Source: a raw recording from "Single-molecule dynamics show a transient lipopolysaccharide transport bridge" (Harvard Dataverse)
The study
The authors film single dye-labelled subunits (LptA, B, C, D or E) of the machine that carries lipopolysaccharide (LPS) from the inner to the outer membrane of bacteria, inferred to be live Escherichia coli.

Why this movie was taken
It is one of several recordings of cells carrying an arabinose-inducible LptC-LptA fusion protein, with uninduced controls. Here the fusion is induced, according to the file name; the arabinose concentration is unknown. Grey spots are labelled LptB, the cytoplasmic ATPase of the inner-membrane complex; the subunit is inferred from strain numbers, and the tag and dye are unknown. Single panel, TIRF: only the cell side next to the coverslip is lit. Cell outlines are not shown. 150 frames, 0.50 s apart (0 to 74.8 s), the start of a 200 s recording; 30.7 µm square crop, 0.080 µm per pixel. No stimulus during the movie. Smoothed, static background subtracted, fixed contrast with the brightest objects saturated; no bleach or drift correction. Brightness and spot counts cannot be compared between movies. Spots can also vanish by bleaching, blinking or leaving the lit zone; some may be dye on the glass.

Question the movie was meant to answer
How do labelled LptB spots behave over time, and how long do they last, when the fusion is induced?

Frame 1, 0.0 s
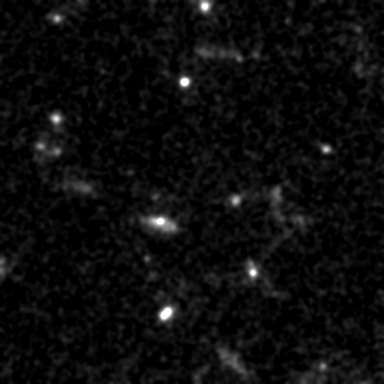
LptB works as a dimer on the cytoplasmic side of the inner membrane, where its ATP cycle drives LptF and LptG to lift LPS out of the bilayer. LptC and then LptA pass the lipid across the periplasm to LptD and LptE, which insert it into the outer surface. LptB never touches the periplasm, so its motion reports on the complex it rides in: free in the inner membrane the complex should diffuse, but bridged to the slow outer-membrane LptDE it should be held nearly still. The induced LptC-LptA fusion covalently joins two links of that chain, so the test is whether it changes how long LptB stays put.

At the start, labelled LptB appears in two forms. About ten compact, near diffraction-limited spots are candidates for held complexes, although one frame cannot show immobility and isolated spots could be dye on the glass. Fainter elongated patches, roughly 2 to 3 µm long, match the size of a rod-shaped cell and probably hold mobile LptB blurred by movement, or cell autofluorescence. One such patch contains a sharp bright spot, the best case for a confined LptB inside a cell. Saturated spots, including an elongated one, may hold several dyes.

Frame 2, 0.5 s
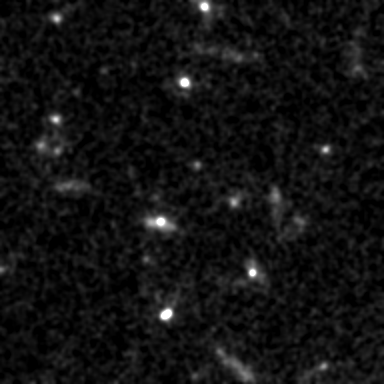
LptB already separates into two behaviours within half a second. Most compact spots stay within about 0.1 µm, whereas a typical inner-membrane protein (D about 0.1 µm²/s in other work) would wander some 0.4 µm in that time. That fits complexes held by a bridge to the outer membrane, but dye stuck on glass would look the same, and one interval says nothing about lifetime.

The elongated patches redistribute their signal while keeping roughly the same cell-sized footprints: one now spreads toward its other end, and another fills out into a thin rod. This favours mobile LptB exploring the membrane over autofluorescence, which should be steadier, though photon noise contributes at this brightness. The sharp spot inside its patch stays put while the glow around it shifts, as expected if held and mobile LptB share one cell.

A dim, compact spot has appeared in a previously empty area; it could be LptB being captured, a dye blinking on or entering the lit zone, or dye landing on the glass.

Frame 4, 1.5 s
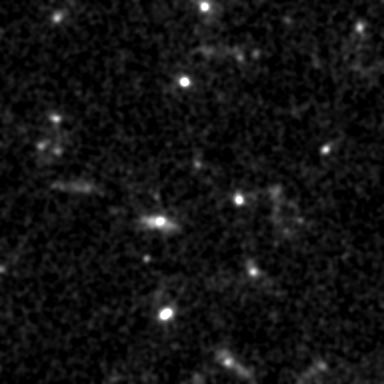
Some LptB appears to switch from mobile to held over this second, as expected when a diffusing inner-membrane complex is caught by a bridge to the outer membrane. The clearest candidate is a hazy spot right of the sharp spot in its glowing patch: it shifts about 0.4 µm, then sharpens and brightens by 1.5 s. A slowing molecule concentrates its light this way, though blinking or moving deeper into the lit zone could contribute, and its stop has yet to be tested.

Within the rod-shaped patch near the lower edge, a focus forms by 1.0 s and keeps its place at 1.5 s, so this confinement probably lies inside a cell. In the upper-right patch, a spot brightens at the end opposite the earlier glow, about 3 µm away, so it is probably a different LptB.

The spot with a faint halo at lower right dims without moving; partial bleaching or blinking explains that as readily as release. Most other bright spots stay fixed.

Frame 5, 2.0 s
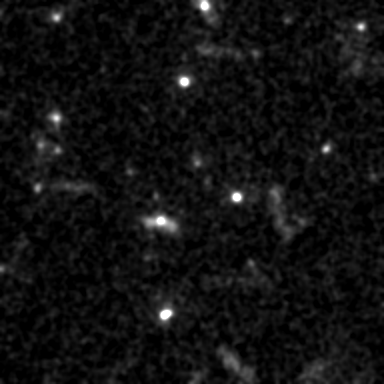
Several short-lived LptB confinements end here, while most bright spots hold their place. In the rod-shaped patch near the lower edge, the focus that formed by 1.0 s dissolves, but the cell-sized glow remains. That is what LptB would look like if its complex lost the bridge and diffused again after about a second, though bleaching of one dye among several mobile ones fits too.

The dimming haloed spot at lower right also vanishes, leaving only a faint, spread-out signal. The light of that whole patch falls by more than half since 1.0 s instead of being redistributed, so dye loss, or a complex leaving the lit zone, explains this ending better than release into the haze.

The proposed capture right of the sharp spot is now less secure: that LptB stays bright and compact but shifts about 0.25 µm while its neighbours barely move, so it may be slowed rather than anchored.

Farther right, dim LptB signal fills out a curved, roughly 3 to 4 µm track, consistent with mobile molecules exploring one or two cells.

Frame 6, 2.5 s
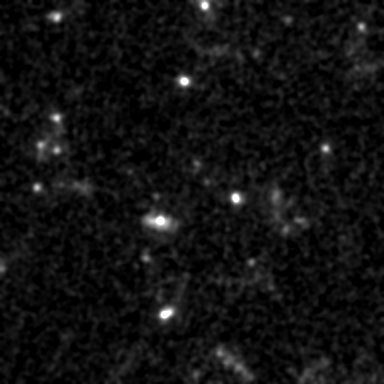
Mobile and held LptB stay clearly separated over this half second. In the thin rod at the left, the glow that ran nearly evenly for about 3.5 µm gathers toward the right part, while the compact spot just beyond its left end holds position and brightness. The curved track also breaks into three patches. Mobile complexes sampling the inner membrane would do this, though with so few photons some of the clumping is noise.

In the central patch, the right-hand lobe fades and the glow shifts left around the sharp spot, which does not move. This repeats the pattern expected of one held LptB among mobile ones.

The proposed capture to the right of that patch regains some support: its LptB moves only about 0.1 µm, less than in the previous step. Below the patch, a faint haze sharpens into a small spot, a possible new confinement that needs more frames to separate from blinking. Most bright spots persist, so their lifetimes remain open.

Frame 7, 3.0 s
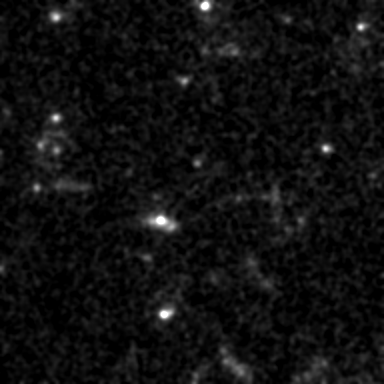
The proposed LptB capture to the right of the central patch ends here, about 1.5 s after it sharpened. Its bright spot is gone, with only a weak trace at the site and a very faint streak toward the curved track. A complex that lost its bridge would spread its light like this as it diffused, but the streak is close to noise and no mobile spot can be followed away, so bleaching or blinking fits equally well.

The fixed bright spot in the upper middle also falls from saturated to dim in one step without moving. That abrupt loss in place suggests bleaching or blinking, probably of one dye among several or partway through an exposure, more than release.

Mobile LptB keeps sampling the membrane: in the central patch the glow swings back to the right around its still-fixed spot, and in the thin left rod it evens out again. Most other bright spots outlast the interval.

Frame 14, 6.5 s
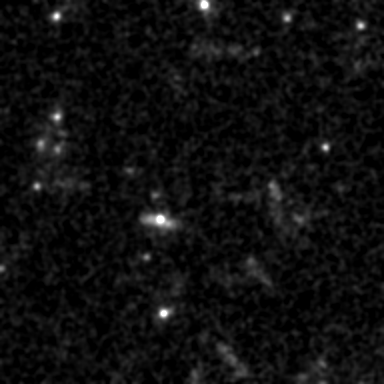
Held LptB now outlasts the one-to-two-second confinements seen earlier: most bright spots keep their places beyond 6 s, sharing only a drift of about 0.1 µm. If these are bridged complexes in cells, the connection to the outer membrane lasts many seconds, but dye on glass would persist too.

The possible confinement below the central patch gains support. Its LptB sharpens by 3.5 s, dims near 5.0 s and recovers at the same site, which suggests blinking or a focus change rather than release and recapture. A second spot about 1.5 µm away shows only at 4.0 s, too briefly to call binding. Near the upper right, a faint spot strengthens by 4.0 s and stays fixed, so capture or dye recovery is possible.

Two spots end in place. The upper-middle remnant fades by 5.0 s, strengthening the bleaching explanation, and the one above the central patch is lost by 6.5 s.

Mobile LptB keeps redistributing around the fixed central spot and along the lower rod, where a focus at 3.5 s disperses by 4.0 s.

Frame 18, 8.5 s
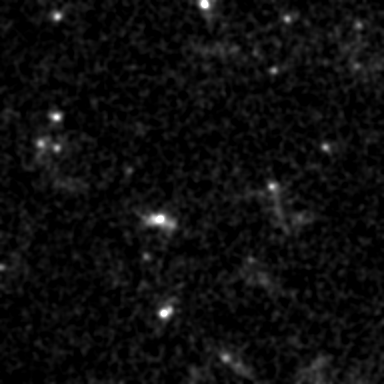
Mobile LptB is again pausing inside cells. In the rod-shaped patch near the lower edge, a focus emerges at 7.5 s and keeps its place through 8.5 s within the surrounding glow. Because it forms inside a cell-shaped signal, capture by an outer-membrane bridge is more plausible here than dye on glass. LptB also concentrates at the upper end of the curved track by 8.5 s, but that end was already brighter at 7.0 and 7.5 s, so molecules crowding at a cell end could explain it.

Two long-held spots weaken in place. The one beyond the thin left rod dims at 7.5 s and is gone by 8.0 s, while the upper-right spot fades over about 2 s, probably from bleaching or focus change rather than release.

An isolated spot lasts only about 1 s around 7.5 s, and another appears at 8.5 s, both ambiguous without a cell-shaped glow. The bright spot below the central patch gains a side lobe, possibly a second LptB nearby.

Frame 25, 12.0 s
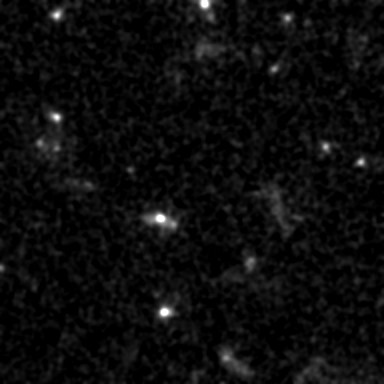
LptB at the upper end of the curved track now gives the clearest pause inside a cell: it sharpens and brightens by 9.0 s, holds within about 0.1 µm through 10.0 s, and is lost by 11.0 s while the track's haze persists. So compact and bright a focus makes my earlier crowding explanation less likely. Capture by an outer-membrane bridge for roughly two seconds fits better, though bleaching could have ended it.

In the lower rod, the focus spreads out at 9.0 s, returns near the same end by 9.5 s and broadens by 12.0 s. One bridge site could recapture LptB, but repeated return to a cell end also suits molecules turning around there. LptB also gathers at one end of the hazy patch below the curved track from 11.5 s, too recent to call binding.

A new fixed spot at far right, from 10.0 s, has no cell-shaped glow, so dye on glass remains possible. The spot below the central patch vanishes by 9.5 s; its earlier blinking favours dye loss. Most bright spots now exceed 12 s.

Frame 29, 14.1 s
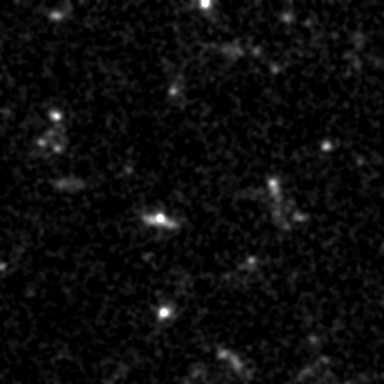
LptB pauses again at the upper end of the curved track: its signal runs along the track at 12.6 and 13.1 s, gathers at that end at 13.6 s and sharpens at 14.1 s. A second visit within about 4 s could mean recapture by one outer-membrane bridge, but it also revives the idea that mobile complexes crowd or turn at a cell end, so my preference for capture was too strong.

The focus in the hazy patch below the track is now firmer evidence of holding. It stays within about 0.2 µm from 12.0 to 14.1 s while haze spreads out beside it, as expected of held and mobile LptB together.

The far-right spot is lost by 12.6 s, yet a faint signal returns in place by 13.6 s, favouring blinking over release. A faint fixed spot above the central patch likewise flares only at 13.6 s. A new spot in the upper middle at 14.1 s is untested. The brightest spots persist beyond 14 s.

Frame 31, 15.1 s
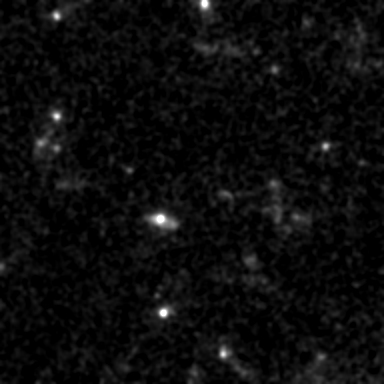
Two pauses of LptB inside cell-shaped signals end in this second, and a third tightens. In the hazy patch below the curved track, the focus held since about 12.0 s dims at 14.6 s as light extends beside it, then becomes a broad, weak blur by 15.1 s. A complex losing its outer-membrane bridge after two to three seconds would loosen this way; bleaching of a held dye among mobile ones remains possible, but should not by itself widen the spot.

At the upper end of the curved track, the second visit fades within about 1 s while haze persists, so it looks more like a passing stop than a long-lived bridge. In the lower rod, LptB again concentrates at the same end, becoming compact by 15.1 s as the rest of the rod dims; recapture or crowding at that end both fit.

The untested upper-middle spot is gone by 14.6 s, too brief to call binding. The brightest fixed spots persist beyond 15 s.

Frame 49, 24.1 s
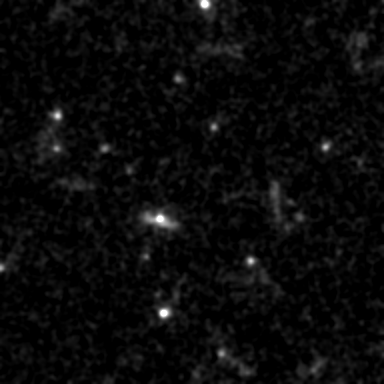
LptB is captured again in the hazy patch below the curved track, and this time it stays longer. After the earlier focus loosened, light spread about 2 µm toward the patch's far end by 18.1 s. A compact spot then re-formed at the former site at 19.1 s and has held within about 0.1 µm through 24.1 s, with haze beside it. Holding for about 5 s fits an inner-membrane complex bridged to the outer membrane, though the repeated position could also mark a cell end.

In the lower rod, the focus holds its end from 14.6 s, loosens around 19.6 s, tightens there again by 20.6 s and weakens by 24.1 s, so LptB appears to alternate between pausing and diffusing.

The bright upper-left spot lasts through 23.6 s, then disappears in one frame, leaving weak haze. One of the three spots in the cell cluster below it is lost in the same frame. Each had stayed fixed since the start, and so abrupt a loss without movement favours bleaching over release. An isolated upper-middle spot flickers in place from 15.6 s, disappearing and returning several times before it steadies after about 22 s, favouring blinking. The central held LptB persists beyond 24 s amid shifting mobile signal.

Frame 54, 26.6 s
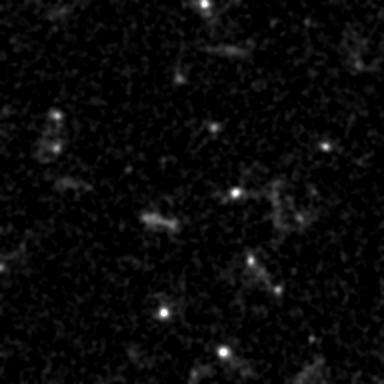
A long confinement inside a cell-shaped signal ends here: the central LptB, fixed since the start, holds through 26.1 s and is gone by 26.6 s, while mobile LptB still fills the patch. Released LptB should brighten the surrounding haze, but the rest of the patch gains no light, and the patch as a whole loses about a third of its signal in one step. That favours bleaching, although a released complex could also spend time on the unlit side of the cell. The 26 s is therefore a minimum holding time, and not the longest so far: two foci in the left-hand cell cluster and the brightest spot, at the end of a faint rod, have also stayed since the start and remain.

In the patch below the curved track, the focus has now held for over 7 s. A second appears about 3 µm away by 26.6 s, joined by haze, so the first probably lies near a cell end.

In the lower rod, LptB tightens at its usual end from 24.6 s and stays compact from 25.1 s, a firmer capture than before. Left of the curved track, a weak haze at 26.1 s sharpens nearby by 26.6 s; slowing or dye recovery could explain it.

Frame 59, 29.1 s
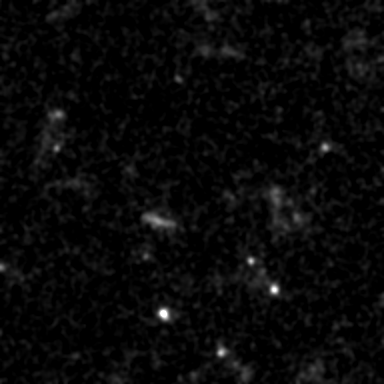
LptB is now held near both ends of the hazy patch below the curved track. The newer focus brightens strongly by 28.1 s, shifts about 0.3 µm and stays compact through 29.1 s. Mobile LptB stopping there would explain this, although a small step deeper into the lit zone could also brighten it. The older focus holds its place for about 10 s despite weakening.

The saturated top-edge focus, fixed since the start, disappears between 26.6 and 27.1 s, just after the central one. It goes in a single frame without moving and leaves only faint haze that does not brighten, so bleaching or a long dark state of the dye is likelier than release.

The spot that sharpened left of the curved track stays put while dimming, recovering and dimming again, then is gone by 28.6 s. Holding for about 2 s is plausible, but the flicker makes dye blinking and loss at least as likely as release.

In the lower rod, the focus drops at 28.1 s as light runs along the cell, yet a weaker focus remains in place. One of several held LptB may have been released or bleached. In the central patch, mobile LptB still fills the rod and no lasting focus re-forms at the lost site.

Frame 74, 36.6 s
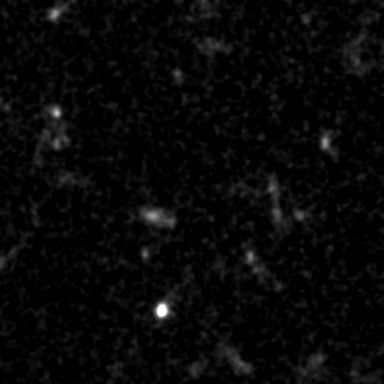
The two LptB foci in the hazy patch below the curved track now part ways. The newer one dims in place by 31.6 s and is replaced by haze, ending about 5 s of holding; dimming before spreading suggests dye loss, with release still possible. A weak spot about 0.4 µm away at 34.1 s blurs within a second, more like a passing pause. The older focus keeps its site despite a dip, about 17 s in all, so one cell can hold LptB long and briefly at once.

At upper left, LptB sharpens by 31.1 s about 0.5 µm from the spot lost earlier and stays near its new site through 35.1 s, a capture candidate. The brightest spot, at the end of a faint rod, nearly doubles its saturated area between about 31 and 34 s without moving, so a second labelled LptB was probably captured there or its dye recovered. In the lower rod, LptB becomes compact at its usual end only around 35.1 s. Left of the curved track, a spot holds from 33.1 to 34.1 s and then vanishes, equally consistent with blinking.

By 36.6 s, the persistent spots shift together by about 0.2 µm, so stage movement may explain their elongation; loosening there is not evidence of release.

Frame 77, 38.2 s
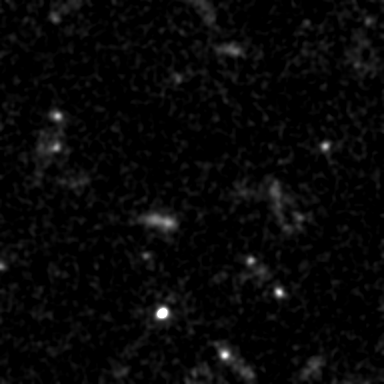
LptB is being held again at both ends of the hazy patch below the curved track. At 36.6 and 37.1 s its signal there is mostly haze running away from the older focus. A spot emerges at the far end by 37.7 s and is sharp and bright by 38.2 s, about 3 µm from that focus and near where the newer one was lost. Mobile LptB stopping there fits, but the return could reflect a bridge site or simply the cell end. The older focus persists, now about 19 s in all.

In the lower rod, LptB goes from diffuse to a sharp focus at the upper end by 38.2 s, while haze fills the rest; one frame cannot yet show capture. In the central patch, the brightest signal switches ends within half a second, so LptB there remains mobile.

The persistent spots become round by 37.1 s and move back together by about 0.2 µm, supporting stage movement over loosening.

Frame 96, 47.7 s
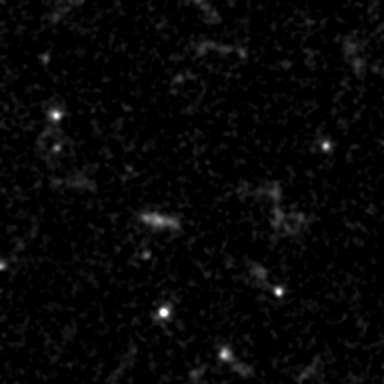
LptB is held longest at the two ends of the hazy patch below the curved track, but their fates now differ. The far-end focus that returned at 37.7 s stays sharp and within about 0.1 µm through 47.7 s, now a holding of about 10 s rather than a passing stop. The older focus weakens by 43.2 s, flickers in place and is lost by 46.2 s, after roughly 27 s. Haze still runs between the two ends but does not brighten as the focus goes, so gradual dye loss fits at least as well as a lost bridge and return to the mobile pool.

In the lower rod, LptB remains concentrated at its usual end in almost every frame from 39.2 s, its steadiest hold so far. In the central patch it stays mobile.

Between 42.2 and 43.2 s, the brightest spot abruptly becomes smaller and rounder, then stays steady. It returns to the size it had before it broadened at about 31 s, so the added LptB was probably lost there by bleaching or release.

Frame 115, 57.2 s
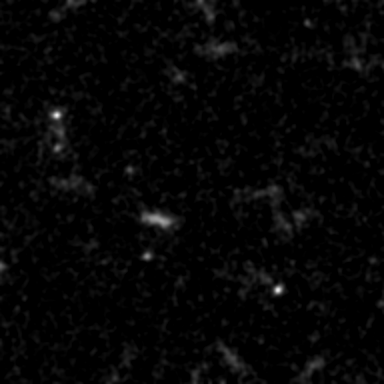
LptB in the hazy patch below the curved track now shows one long hold beside one brief stop. The far-end focus keeps its site through 57.2 s, about 19 s since it returned, as expected of a complex bridged to the outer membrane, although it dims from 56.2 s. At 54.2 s, and in that frame only, a second bright spot sits about 0.4 µm from it, on the side facing the cell's haze, so a mobile LptB probably paused there.

In the lower rod, the steadily held focus disappears in one frame at 55.2 s, after about 16 s. Faint signal still runs along the whole rod, but it does not brighten and the light of the rod falls by roughly half, so bleaching is favoured over release into the mobile pool. While held, this LptB wandered about 0.15 µm, more than the fixed spots, as if confined to the cell end rather than rigidly anchored.

The brightest spot vanishes by 49.2 s and the isolated right-hand spot by 54.2 s, neither leaving new haze. The former had already dropped once, so stepwise bleaching is likely; the latter has no clear cell under it and may be dye on glass. Neither gives a true bridge lifetime. LptB in the central patch remains mobile.

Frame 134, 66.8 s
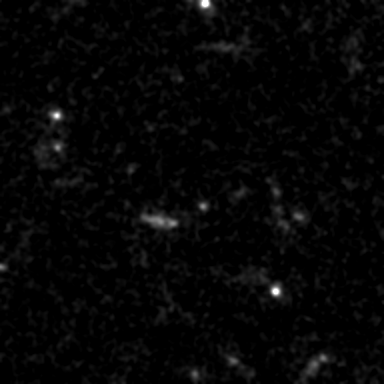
LptB is still held at the far end of the hazy patch below the curved track at 66.8 s, but perhaps not the same molecule throughout. The focus dims until 57.7 s, then brightens about 0.3 µm away by 58.2 s and stays near the new place. Either one complex slid along the cell end, or a second LptB stopped there as the first was lost. If it is one complex, its hold of about 29 s has outlasted the central LptB's 26 s minimum.

Foci form elsewhere. At the top edge, a saturated spot appears in a single frame at 63.3 s, within about 0.1 µm of the site lost at 27.1 s, and stays put. With no haze drawn down beside it, recovery of a dark dye is likelier than fresh capture. In the lower-right rod, LptB concentrates near one end from 62.2 s, drifting about half a micrometre.

Left of the curved track, a bright LptB appears at 63.3 s in a faint rod, moves about 0.6 µm to the rod's end by 64.8 s and fades by 65.3 s: slow, confined motion rather than anchoring. A weaker spot about 1.4 µm beyond, from 65.3 s, marks the same place as one seen from 48 to 53 s, so it is probably a blinking dye. The weak spot below the central patch fades gradually without spreading, favouring dye or focus loss. Central LptB remains mobile.

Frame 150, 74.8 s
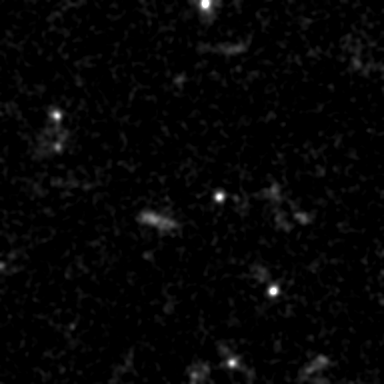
LptB is still held at the far end of the hazy patch below the curved track at 74.8 s, about 37 s since its return, or 17 s if the 0.3 µm step at 58 s was a change of molecule. Two foci in the left-hand cell cluster outlast it: they have kept their places within about 0.1 µm, apart from shared drift, for the whole 74.8 s. Stable bridges would do this, but so would an aggregate at a cell end or dye on the glass.

Shorter holds come and go elsewhere. In the lower-right rod, the candidate dims into cell-length haze by 69.3 s, after about 6 s; the haze does not brighten in return, so release is not shown. In the lower rod, LptB is diffuse at 70.8 s, then a compact focus appears at 72.3 s and stays to 74.8 s, about 0.7 µm farther along the cell than the usual site. The light of the rod rises with it instead of moving from the haze, so dye recovery or entry into the lit zone fits as well as capture. The top-edge spot has now stayed about 11 s.

Right of the central patch, a spot at the end of a faint rod flickers in place from 68.8 s, suggesting blinking or repeated stops.

LptB thus shows pauses of seconds and holds of tens of seconds. Uninduced recordings contain both too, so neither can be credited to the fusion.

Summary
LptB powers LPS extraction from the inner membrane, and its motion reports whether its complex is free there or probably bridged to slow outer-membrane LptDE. Throughout the movie, labelled LptB appears as rod-shaped haze, probably mobile molecules plus some autofluorescence, and as compact foci that are fixed or confined. Both can share one cell.

In the lower rod, a focus forms at 1.0 s and dissolves by 2.0 s, followed by further cycles and a hold of about 16 s that ends at 55.2 s. The central focus is fixed from 0 to 26.1 s, then disappears. The top-edge focus is lost at 27.1 s and reappears at the same place at 63.3 s. In the patch below the curved track, one focus lasts from 19.1 to about 46 s; another returns at 37.7 s, steps 0.3 µm near 58 s and remains at 74.8 s. Two foci in the left-hand cell cluster stay fixed throughout.

Repeated capture and release could explain these changes, but most endings look more like dye loss.

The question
Partly answered. With the fusion reportedly induced, candidate confinements last from about 1 to 3 s (1.0 to 2.0 s, 8.5 to 10.5 s, 12.0 to 15.1 s) to tens of seconds: at least 26 s for the central focus, about 27 s for one in the patch, up to 37 s for its far-end neighbour if that is one molecule, and the whole 75 s in the cluster.

Release is best supported at 15.1 s, where the focus widens while the patch keeps its light, within noise. At 26.6 s and 55.2 s the focus goes in one frame, the haze gains nothing and the cell loses a third to a half of its light, so bleaching is likelier and these durations are minima. An isolated right-hand spot with no clear cell under it lasts over 50 s, so immobility alone does not prove a bridge. In two uninduced recordings spots also last tens of seconds, some for the full 75 s, and the median spot duration is 2 to 3 s in all four movies compared. This shows no clear effect of the fusion, but one field per movie and uncorrected bleaching cannot exclude one.

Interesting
1. LptB is held at two levels of tightness. The cluster and central foci stay within about 0.05 µm, while the lower-rod and far-end foci wander 0.10 to 0.15 µm and the far-end one slips further over 20 s. The first could be bridges to an outer membrane whose proteins are reported to be immobile (PMC11912417), the second looser confinement. Confidence is moderate for the motion, low for its cause. Tracking LptB and LptD together would test this.

2. Returns to a former site may not be recapture. The top-edge focus comes back in a single frame within 0.1 µm after 36 s, and the lower-rod focus at 72.3 s adds light without draining the haze and sits 0.7 µm from the old site. Long dye dark states explain both. Confidence is moderate; the same dye fixed on glass would show how often it recovers.

3. Long holds favour cell ends. Averaging the haze reveals the rods, and at least six long-held foci sit at rod ends against one clear case near mid-cell. Old outer-membrane proteins collect at poles (PMC4684144), yet LptD clusters are reported to be spread at random over the cell (PMC11912417), so aggregates or slower diffusion at the ends are alternatives to bridges. Confidence is moderate for the pattern, low for its cause. Cell outlines and simulated diffusion in rods would help.

